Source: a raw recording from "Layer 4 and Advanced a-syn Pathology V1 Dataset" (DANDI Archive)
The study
Alpha-synuclein preformed fibrils, which seed Lewy-like aggregates, were injected into mouse primary visual cortex (V1), and neuronal calcium was imaged there in vivo: layer 4 at 3-6 months after injection, and other mice at an advanced stage, 11-13 months.

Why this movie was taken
It is one of many runs, some spontaneous and some with visual stimulation, collected to follow cortical activity. This is a spontaneous run in live Thy1-jRGECO1a mouse 1127, 11 months after injection; the file does not say whether it received fibrils or was a control. Two-photon imaging of jRGECO1a, a red calcium indicator in excitatory neurons, brighter when they fire; it does not label aggregates. Left: fluorescence. Right: rise above baseline (dF/F, each pixel against its 30th percentile in this clip), black 0% to white +63%; fine speckle is noise, embossed edges are tissue motion. The clip is 150 frames, 0-59.6 s, about 0.4 s apart, from raw frames 276-875 of 3000, four averaged per frame, rigidly aligned (shifts up to 4 px) and smoothed in time and space, so brief events are blurred. Bleaching uncorrected. Scale and cortical depth not given; orientation may be rotated or mirrored. Not selected for content; may be uneventful.

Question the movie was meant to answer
Without a recorded stimulus, does fluorescence change in this field, and if so where, when and how synchronously?

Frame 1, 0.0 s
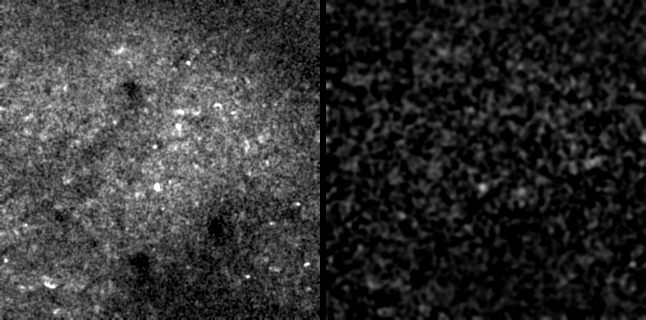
The tissue is visual cortex of a living mouse, a mesh of excitatory cell bodies, dendrites and axons in which many neurons carry jRGECO1a. When such a neuron spikes, voltage-gated channels admit calcium, which binds the sensor and brightens it; pumps and buffers then clear the calcium. In V1 of anaesthetised Thy1-jRGECO1a mice the cell-body signal halves within about 0.1-0.2 s after a response (PMC6181368), so glow that lasts for seconds needs continuing input. Even without a stimulus, recurrent cortical and thalamic input, shaped by arousal, normally drives sparse firing and sometimes shared bursts. In fibril-injected animals, alpha-synuclein aggregates could disturb this balance, but this mouse's treatment is unknown and aggregates are not labelled.

At the start, the network looks mostly quiet. A diffuse haze, probably neuropil, fills the field, and few cell bodies stand out. The dark gaps are probably blood vessels, which lack the sensor or shadow tissue below. The compact bright puncta may be processes cut in cross-section, sensor accumulated in lysosomes, as reported for these mice (PMC6181368), or age-related lipofuscin; their brightness alone does not show firing. In dF/F, one central punctum, a faint soma-sized patch beside it and a small elongated spot nearby sit modestly above baseline. These could be weak local calcium signals, but one frame cannot separate them from noise or motion, and no field-wide synchrony appears.

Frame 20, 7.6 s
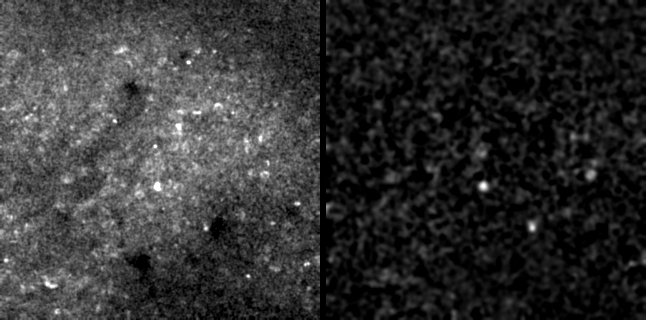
The network stays sparse, with two weak shared rises in place of a burst. The neuropil haze lifts by roughly 3-4% in every part of the field around 2.4 s and again around 5.2 s, then sinks back within about a second. Weak input reaching many axons and dendrites together, perhaps with a flicker of arousal, could do this. On top of it a few small spots brighten: one toward the right edge at 2.4 s, another to the right of the large vessel-like gap, faint at 2.4 s and strong at 5.2 s, and a third at that gap's near edge at 7.6 s, when the haze is low. Calcium entry into individual dendrites or axonal boutons could raise them, as could small neuron parts shifting in and out of focus. Brain movement is a serious rival, because both haze rises come with a slight slide of the tissue, and rigid alignment cannot correct depth shifts.

The central punctum noted at the start is again above baseline, varying and strongest at 7.2-7.6 s, while its neighbour rises at 2.4 and 6.4 s but not at 7.6 s. That mismatch argues against one steadily shared signal, but does not prove independent firing. No cell body shows a convincing transient.

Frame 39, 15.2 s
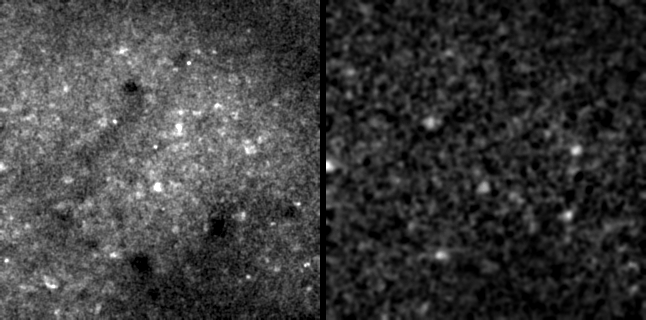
The cortex passes from scattered signals through a lull to the sudden start of a field-wide rise. Around 8.8-9.2 s the neuropil lifts again by about 3%, and a spot beside the upper gap and the one right of the large gap brighten with it. In the upper left, a compact structure, larger than the fine puncta and perhaps a small cell body, nearly doubles its signal above its surroundings at 9.2-9.6 s and is back by 10.4 s, while the tissue around it looks unchanged; calcium entry fits well. Another spot closer to the centre follows at 10.0 s. From 11.2 to 12.8 s little but the central punctum stays raised.

At 15.2 s five separated spots, from the left edge to the right side, stand out, and the haze has risen by about 6% everywhere within 0.4 s. Common recurrent or arousal-linked input to many neurons could do this; a brief focus shift could add to the spots, although the large gaps hold their positions. The spot right of the large gap, seen at 2.4 and 5.2 s, has now brightened with each haze rise, as a process sharing that input would. The central punctum never settles, so slow bleaching or focus drift may explain its elevation better than firing.

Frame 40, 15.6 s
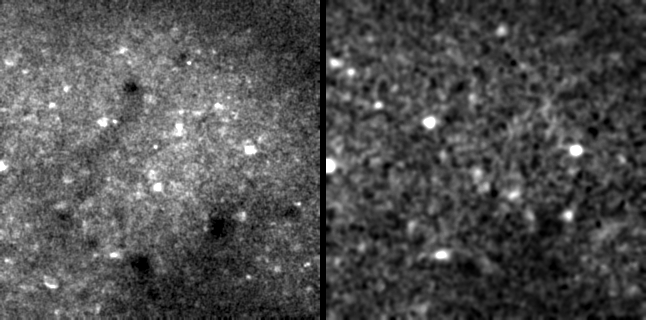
The shared activity grows within 0.4 s into the strongest event so far. The neuropil between the spots brightens by roughly another 9%, to about 18% above baseline, and does so almost equally in every part of the field. Of the five spots raised at 15.2 s, those at the left edge, left of centre, toward the right and at the lower left reach the top of the dF/F scale, and smaller ones join at the upper left and top. A rise this broad and even is what many fine axons and dendrites loading calcium together would give, probably through common recurrent or arousal-linked input. In mouse V1, stimulus-independent neuropil fluctuations are coherent over at least 200 micrometres (PMC5519560). The persistent bright puncta do not brighten in proportion, so a change in laser power or detection is unlikely.

The brain also moves. Several fine puncta dim in raw fluorescence just as others appear, as expected if the focal plane shifted in depth, so the individual spots may be displaced structures. Movement and activation probably come together here, since in awake mice body movement often accompanies cortical activation. The central punctum does not join the surge, which weakens any reading of it as part of this group.

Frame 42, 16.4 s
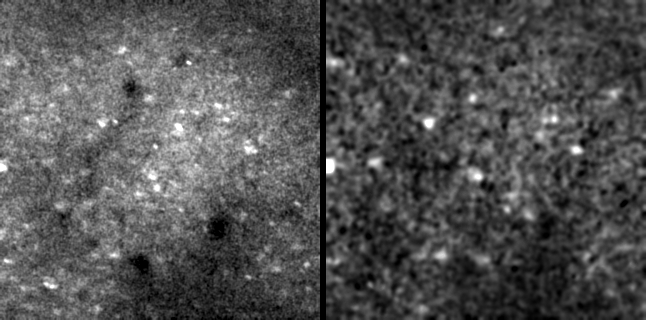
The field-wide rise reaches its peak and begins to ebb slowly, while the spots on top of it change faster. The neuropil stands about 21% above baseline at 16.0 s and still 19% at 16.4 s, everywhere in the field. jRGECO1a would lose most of its light in this time if calcium were simply cleared, so the network is probably still receiving shared input. By 16.4 s the spot beside the large gap is nearly gone and those toward the right and at the lower left have weakened moderately; left of centre has weakened less, and the left edge stays at the top of the scale. Unequal decay could reflect different calcium loads.

Yet other spots, near the centre, toward the left and beside the upper gap, emerged at 16.0 s as the first ones were peaking. In raw fluorescence, the bright structure toward the right breaks into smaller points, and several upper-left puncta dim. That exchange suggests neighbouring processes entering and leaving the focal plane, with a small brain movement during the activation. The synchrony is therefore best read from the haze; for the single spots, staggered firing and displacement remain possible.

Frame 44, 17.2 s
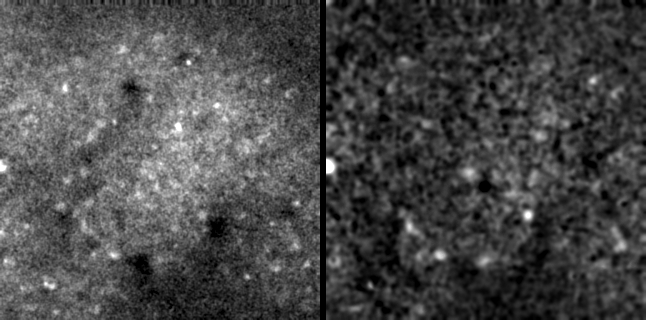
The shared neuropil signal is running down, as a population event does when its input wanes. The haze drops smoothly from about 19% above baseline at 16.4 s to 14-15% at 17.2 s, and over 0.8 s the spot left of centre fades stepwise almost into it; calcium clearance could explain both.

Movement is superimposed. A bright punctum just below centre disappears from raw fluorescence and leaves a patch well below its own baseline. Calcium extrusion would normally return a process to rest rather than carry it so far below, so the punctum has probably left the focal plane. Fine structure is blurred across the field, the cluster toward the right dissolves, and an upper-left punctum and a short process at the lower left appear.

The left-edge structure stays at the top of the scale, so it may hold prolonged calcium or be a bright object newly shifted into view. A spot close to the large gap brightens, but at a different place from the one at its rim at 7.6 s, so it is probably another process, newly active or newly in focus. Synchrony is supported for the neuropil; for these single structures it is not.

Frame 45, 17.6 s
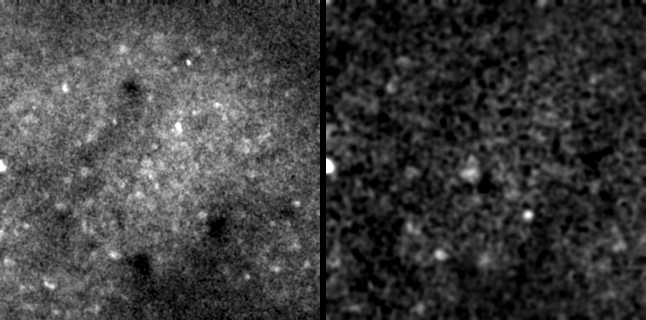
The diffuse neuropil signal keeps falling, from about 14-15% to 10% above baseline in 0.4 s, most clearly through the upper part of the field. Falling calcium across many fine axons and dendrites as the shared input ends is the simplest reading, because the fall continues the smooth decline since 16.0 s; the two upper-right spots fade with it. A small depth shift could contribute, since the tissue is still displaced.

Displacement best explains the area just below centre. A patch there grows and brightens while the below-baseline area beside it enlarges, as expected if neighbouring structures trade places in the focal plane. The left-edge structure and the spot by the large gap hold their signals while the haze drops. They are therefore not simply following the neuropil, and sustained local calcium or lasting displacement remains possible. The short lower-left process weakens, and no cell body clearly fires.

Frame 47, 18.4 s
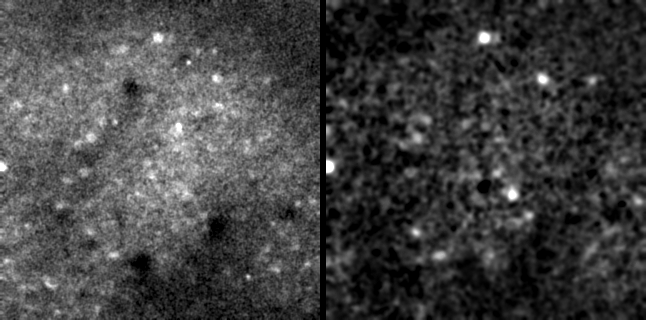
A second, smaller set of scattered structures brightens, and here displacement is at least as likely as shared firing. A spot just below centre leads, already clear at 18.0 s while a faint one appears near the top; by 18.4 s both reach the top of the dF/F scale, joined by one in the upper right. Weaker spots also rise left of centre and at the lower left. Calcium entering a few boutons or dendrites after common input could produce such staggered onsets, although temporal smoothing blurs their order.

The neuropil, having sunk to about 8-9% above baseline at 18.0 s, recovers to 11% by 18.4 s, so shared activity continues but at about half its peak. The tissue is now as far from its earlier plane as at any time so far, while the haze is much lower than at 16.0 s; haze and displacement therefore do not simply follow each other. Meanwhile, the patch below centre and the spot by the large gap fade, and a small dark gap toward the right edge becomes clearer as a nearby punctum dims, as a focus shift would predict. The below-baseline area and left-edge signal persist, suggesting that the tissue has not returned.

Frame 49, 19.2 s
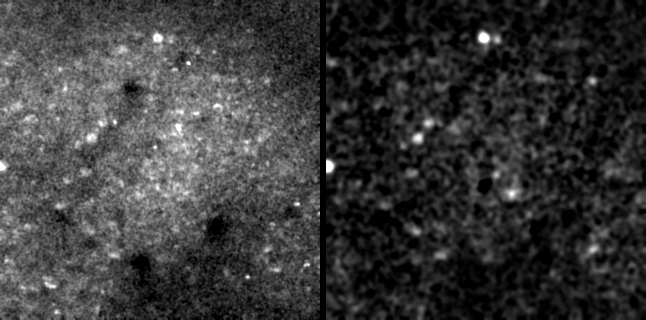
The second set of scattered structures comes apart rather than decaying together. The upper-right spot weakens slightly at 18.8 s and is gone by 19.2 s, and the spot just below centre holds through 18.8 s before dimming. Meanwhile, a pair of neighbouring spots left of centre rises by 18.8 s and largely persists, and the top spot stays near the top of the scale. Calcium clearance could explain the falls and later input to one branch the paired rise, since the two may belong to a single dendrite or axon.

The neuropil haze eases to about 8% above baseline by 19.2 s, so the shared activity that began at 15.2 s is at a low ebb but has not ended. Several puncta in raw fluorescence also become smaller and crisper, with new fine points near the centre, suggesting that a slightly different plane is in focus or that the brain moved less during averaging. The persistent below-baseline area and left-edge signal fit lasting displacement, though independent local calcium entry remains possible.

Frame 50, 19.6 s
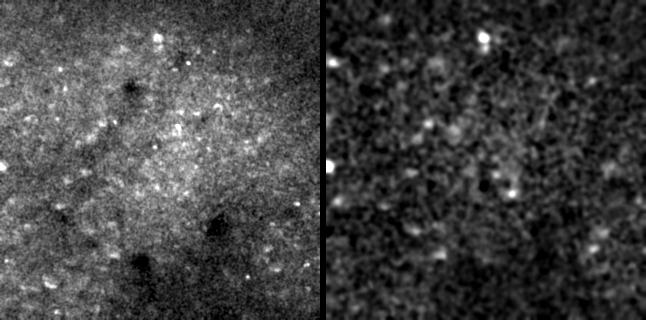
The shared neuropil signal is rising again, from about 8% to 12% above baseline in 0.4 s and in all parts of the field, so common input probably returns rather than the earlier event simply dying away. To the right of the paired structures, a broader, roughly soma-sized patch lifts slightly with it, perhaps an out-of-focus cell body, but too faintly to show firing.

The pair left of centre separates, which weakens my suggestion that one input to a single dendrite or axon raised both. The lower member loses much of its signal within 0.4 s while its neighbour stays clearly raised. Faster calcium clearance in one bouton or branch could do this, but a small tilt or depth shift would also remove one and spare the other.

Displacement gains support at the top spot, where a faint companion beside it vanishes as another appears just below. The below-baseline area near the centre also shrinks, so its tissue may be moving partly back toward its earlier plane. Two spots emerge along the left edge, where tissue can easily shift into view.

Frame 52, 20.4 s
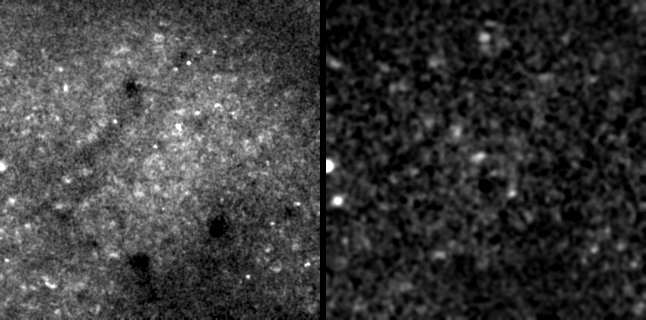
The neuropil reaches a second peak, about 14-15% above baseline at 20.0 s, and falls to 8-9% by 20.4 s, with most raised spots fading together. A shared calcium rise ending fits this best: the pattern of fine puncta stays much the same while the haze falls across the whole field, whereas at 15.6 s the two changed together. Movement still plays a part, as a thin dark line, probably a capillary, becomes clear beside the upper gap and the small gap near the right edge sharpens. Vessel shadows do not depend on calcium, so a slight change of plane accompanies the fall.

The top spot holds through 20.0 s before dimming sharply, while the spot left of centre fades. The soma-sized patch strengthens at 20.0 s, then shrinks, too weakly to establish a cell-body transient. The lower left-edge spot reaches the top of the scale at 20.0 s and holds, and an elongated spot near the centre brightens against the fall; local calcium entry or displacement could explain both. The below-baseline area enlarges again, so the partial return I suggested at 19.6 s did not last.

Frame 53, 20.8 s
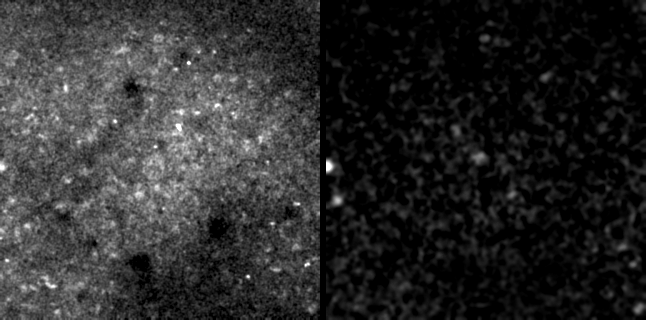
The shared signal collapses: within 0.4 s the neuropil falls from about 8-9% above baseline to within about 1% of it, and only toward the top does it dip slightly below. The fall belongs to the descent from the peak at 20.0 s and probably marks the end of common input, with calcium cleared from many axons and dendrites at once. The persistent puncta keep their contrast and the fine structure changes no more than in quiet stretches, which argues against a large depth shift or a change in illumination; a slight tilt could explain why the top dips furthest.

Some change of plane is visible. The thin capillary-like line beside the upper gap fades, while a ring-shaped cell body, probably a neuron whose nucleus excludes the sensor, becomes clearer left of the centre. The ring shows anatomy, not firing.

The central spot dims and broadens, and the top and lower left-edge spots fade with the haze, so separate calcium clearance is hard to claim for any of them. Only the upper left-edge structure stays near the top of the scale. The synchronous activation, for now, is over.

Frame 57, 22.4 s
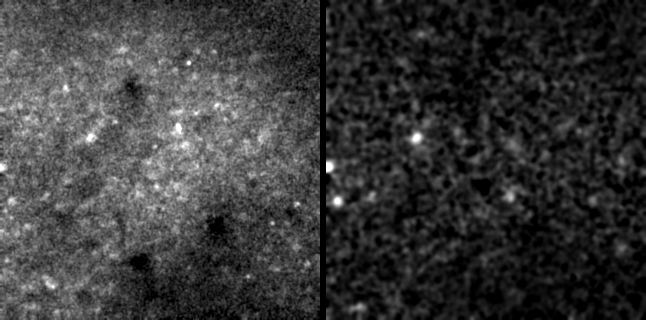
The haze reaches its lowest point at 21.2 s, about baseline, and then climbs to 8-9% above it by 22.4 s, the start of a third shared rise. Renewed common input to many axons and dendrites fits, as the recovery covers the whole field. Against it, one small structure to the lower left of the upper gap brightens earlier and much more strongly. It emerges at 21.6 s, reaches the top of the dF/F scale by 22.0 s and holds. It lies where the lower member of the pair stood at 18.8 s, so the same process probably brightens twice. Many of the brightest puncta keep their places until 22.0 s, making this a better candidate for local calcium entry, perhaps into a dendrite or bouton, than most earlier spots. A tilted process sliding into focus could still do it, as a short streak extends from the spot by 22.4 s.

By 22.4 s fine puncta blur or vanish and the ring-shaped cell body is no longer distinct, so movement accompanies the new rise. The below-baseline area near the centre persists. The two left-edge structures dip and rebound on different schedules, the upper one still weak at 22.0 s, so they show neither steady calcium nor clear synchrony. No cell body visibly fires.

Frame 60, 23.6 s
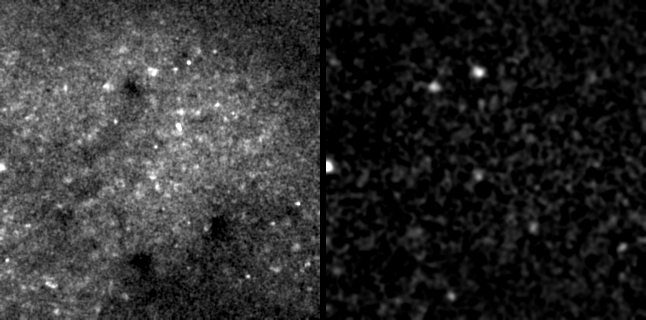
A third shared rise crests and ends. The neuropil climbs to about 12% above baseline at 22.8 s, in all parts of the field, and is down to about 2% by 23.6 s. A brief volley of common input followed by calcium clearance fits this pulse, since the fine structure alters only a little more than in quiet stretches, though some movement comes with it.

The local calcium candidate I favoured at 22.4 s weakens. Its spot collapses by 22.8 s, leaving a faint oblique streak, and the whole short process is lost by 23.2 s. Clearance of calcium could be this quick, but as the process vanishes two structures flanking the upper gap emerge together at 23.2 s and strengthen by 23.6 s, while fine puncta sharpen across the raw fluorescence. That exchange fits a new focal plane better than one process firing after another, although common input to the flanking pair remains possible. The pair grows while the haze falls, so it does not belong to the shared pulse. The lower left-edge spot fades as its neighbour briefly peaks, whereas the upper left-edge structure and the below-baseline area persist. No cell body shows a clear transient.

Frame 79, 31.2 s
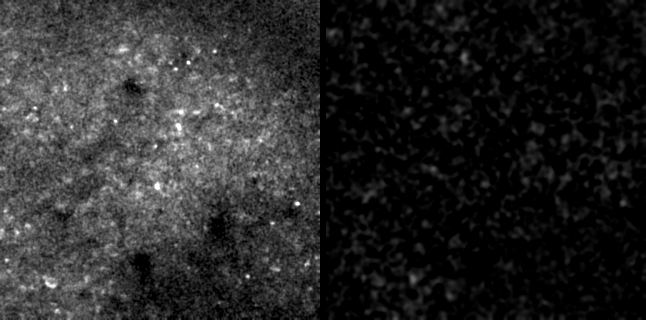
The cortex settles into its quietest stretch so far: the neuropil stays within about 1% of baseline, so the shared input has probably ended and the tissue has returned near its usual focal plane. The pair flanking the upper gap is nearly gone by 24.8 s, while the left-edge structure dips at 24.4 s, rebounds briefly at 25.2 s and is a trace by 26.0 s. Calcium clearance could explain either fade. However, a bright punctum just below centre, the one lost at 17.2 s, reappears by 24.8 s and stays, with only a modest dF/F elevation. Its return alongside these losses strengthens displacement as the explanation for many of the earlier small spots, including the apparently sustained left-edge signal; it does not account for the three field-wide pulses.

From 26.0 to 28.8 s only weak fluctuations remain. At 30.0 s one small lower-left structure brightens alone, with faint patches left of centre, and is almost gone by 31.2 s. A brief local calcium rise or a small focus shift could do this. Neither the neuropil nor any cell body shows a clear transient, so no synchronous activity is evident, though sparse spikes could go undetected.

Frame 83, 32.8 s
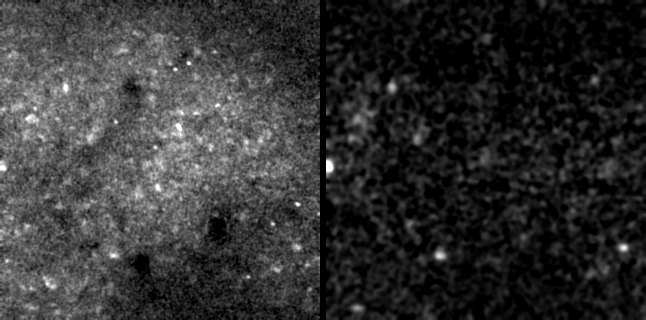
The quiet stretch ends as scattered small structures and a weak neuropil haze rise together, probably a small shared activation with a shift of the brain. Little changes in dF/F through 32.0 s. At 32.4 s the haze lifts faintly, with spots beside the left edge, at the upper left, left of the lowest gap and toward the lower right. By 32.8 s these strengthen, the left-edge spot to the top of the scale, and the haze stands about 4% above baseline, less in the upper part of the field.

A weak arousal-linked input reaching many axons and dendrites could produce this near-synchronous onset. Yet fine structure changes in the same frames: by 32.8 s the small gap toward the right edge is less distinct while the punctum below centre and one near the top dim. Calcium entry would not reshape shadows, and since the haze and the structural change begin together, neither can be given the lead. The scattered layout recalls 15.2-15.6 s, though the haze is about a fifth as strong, so either a recurring group or a repeated displacement is possible. No cell body clearly fires.

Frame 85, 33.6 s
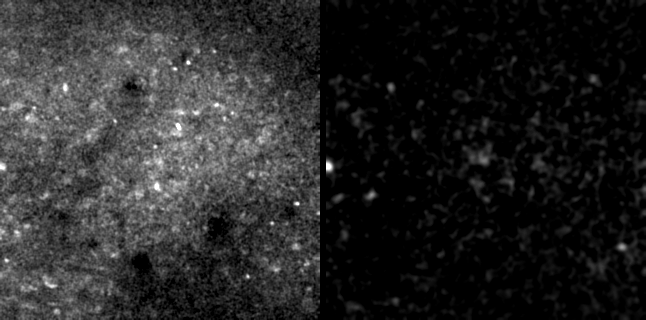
The brief shared rise ends within 0.8 s, and its parts do not decay together. The neuropil haze falls stepwise to baseline by 33.6 s, a pace that calcium clearance after weak common input could produce. The spot left of the lowest gap shrinks by 33.2 s and is then lost, the upper-left and lower-right spots fade more gradually, and the left-edge structure stays at the top of the scale. As the haze drops, the small gap toward the right edge returns and fine puncta sharpen in the upper right, suggesting that the tissue is moving partly back toward its earlier plane.

The compact upper-left structure that brightened at 9.2 s does so again, moderately, peaking about 33.2 s while the haze falls and weakening by 33.6 s. Its surroundings look as stable as usual, so a repeated calcium transient in one cell body or thick dendrite is plausible. A patch near the centre also emerges at 33.2 s and spreads irregularly by 33.6 s. It could be weak calcium entry into an out-of-focus cell body or local neuropil, but it is too faint and ragged to establish firing. A small spot below the left-edge structure appears and holds, perhaps another displaced process.

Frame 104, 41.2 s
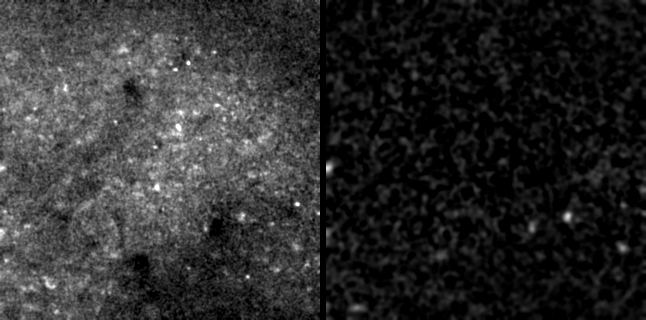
The network falls back to near quiet, broken by small, repeated episodes in which the same few structures return. By 34.8 s the left-edge structure and the ragged central patch are gone. At 36.4-37.2 s the left-edge structure is again at or near the top of the scale, with faint spots left of the lowest gap, toward the lower right and right of the large gap, and it fades by 37.6 s.

At 38.4-38.8 s the left-edge structure is back, with spots left of the lowest gap and, faintly, right of the large gap; all are gone by 40.0 s. By 41.2 s the left-edge structure returns, and a pair now flanks the large gap, at the sites noted at 5.2 and 7.6 s. Each episode coincides with a slight lift of the neuropil, about 2-3% above baseline, so weak common input could be loading these processes with calcium. But the tissue also shifts a little, with the gap between the pair narrowing at 41.2 s, which calcium cannot explain. A body movement that both activates cortex and displaces it would give this pattern, so recurrence alone does not show that these structures fire together.

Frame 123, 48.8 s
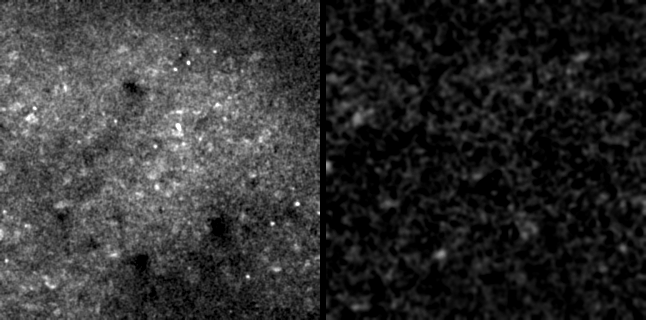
The field yields its best candidate for one neuron's calcium signal, and no population burst. In the upper left, the compact structure that brightened at 9.2 and 33.2 s does so most strongly: barely raised at 46.4 s, it more than doubles its signal above its surroundings by 47.6 s and is weaker and more diffuse by 48.8 s. Calcium entering a small cell body or thick dendrite over repeated spikes and then being cleared fits that pace. The neuropil falls as it peaks, so it is not just following the haze, and neighbouring puncta and the punctum below centre hold steady through the peak. That punctum dims and small vessel-like gaps sharpen only by 48.8 s, when the structure is already fading, so tissue moving into focus is a weaker explanation, though without a reference label it cannot be excluded.

Elsewhere, structures trade places. At 42.4 s a spot beside the upper gap appears as the left-edge structure and the pair flanking the large gap nearly vanish; by 43.6 s those return and it is gone, favouring repeated displacement. The weak haze at 46.4 and 48.8 s, about 4% above baseline and low between, could be slight shared input or the same movement.

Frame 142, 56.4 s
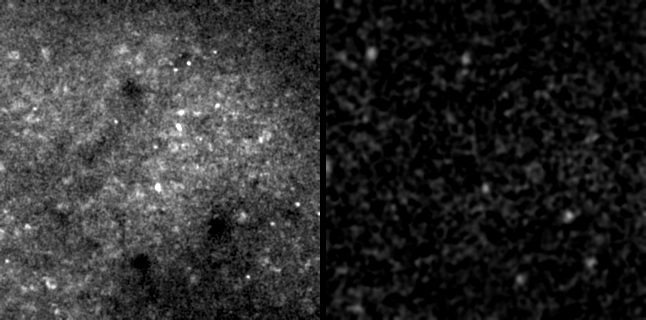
The network stays sparse, and the best candidate for one neuron's calcium signal ends. The upper-left structure is back near its resting level by 50.0-50.4 s, as calcium clearance would predict, and is hard to find in raw fluorescence through most of the next seconds. The punctum below centre, dimmed at 48.8 s, has brightened again by 51.2 s, so a return toward the usual focal plane could add to the fade; but the same structure has now risen and fallen on three occasions, which suits intermittent firing of one cell.

A lower right-edge structure is bright from 50.0 through 52.8 s and weaker by 53.6-54.0 s. It could hold calcium for seconds, but at the border tissue can easily shift into view. A small spot left of centre, at the site that brightened at 18.8 and 22.0 s, peaks at 51.6-52.0 s and is gone by 52.8 s. Near the upper-left corner, another is strong at 55.2-56.0 s and weaker by 56.4 s, while spots near the top, right of the large gap and toward the lower right join around 55.6-56.4 s. These staggered rises could be local calcium entry or another small displacement. The neuropil barely follows, so no population burst is evident.

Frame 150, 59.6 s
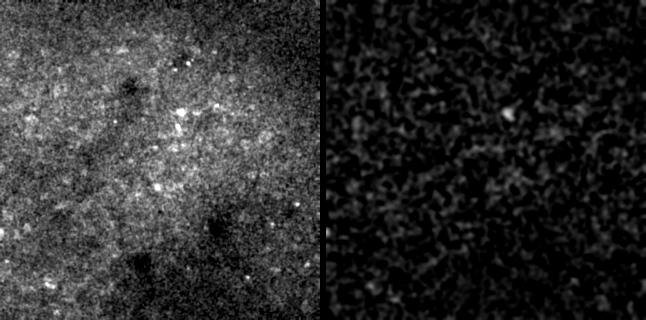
The cortex ends this clip sparse and unsynchronised, with small structures still rising in turn. The scattered group from 56.4 s fades by 57.6 s. A lower-left structure then holds from 57.6 through 58.4 s, with a weaker one near the top, and both are largely gone by 59.2 s. As they fade, a bright punctum just above the centre climbs from a trace at 58.4 s to about three-quarters of the dF/F scale and stays there. Calcium entering one bouton or dendrite could do this, but the punctum below centre dims and a left-edge structure returns in raw fluorescence, so a small focus shift is likelier. The coarser speckle at 59.6 s is probably noise, because smoothing has fewer frames at the clip's end, so it does not show a neuropil rise.

Overall, fluorescence changes synchronously in the neuropil, most strongly in the pulses at 15.2-23.2 s, which reached about 21% above baseline and are probably shared calcium activity, accompanied by movement. Small rises, as at 32.8 s, are harder to separate from movement. One upper-left structure gives repeated transients that fit a single neuron; most other spots may be displaced tissue. No alpha-synuclein effect can be inferred.

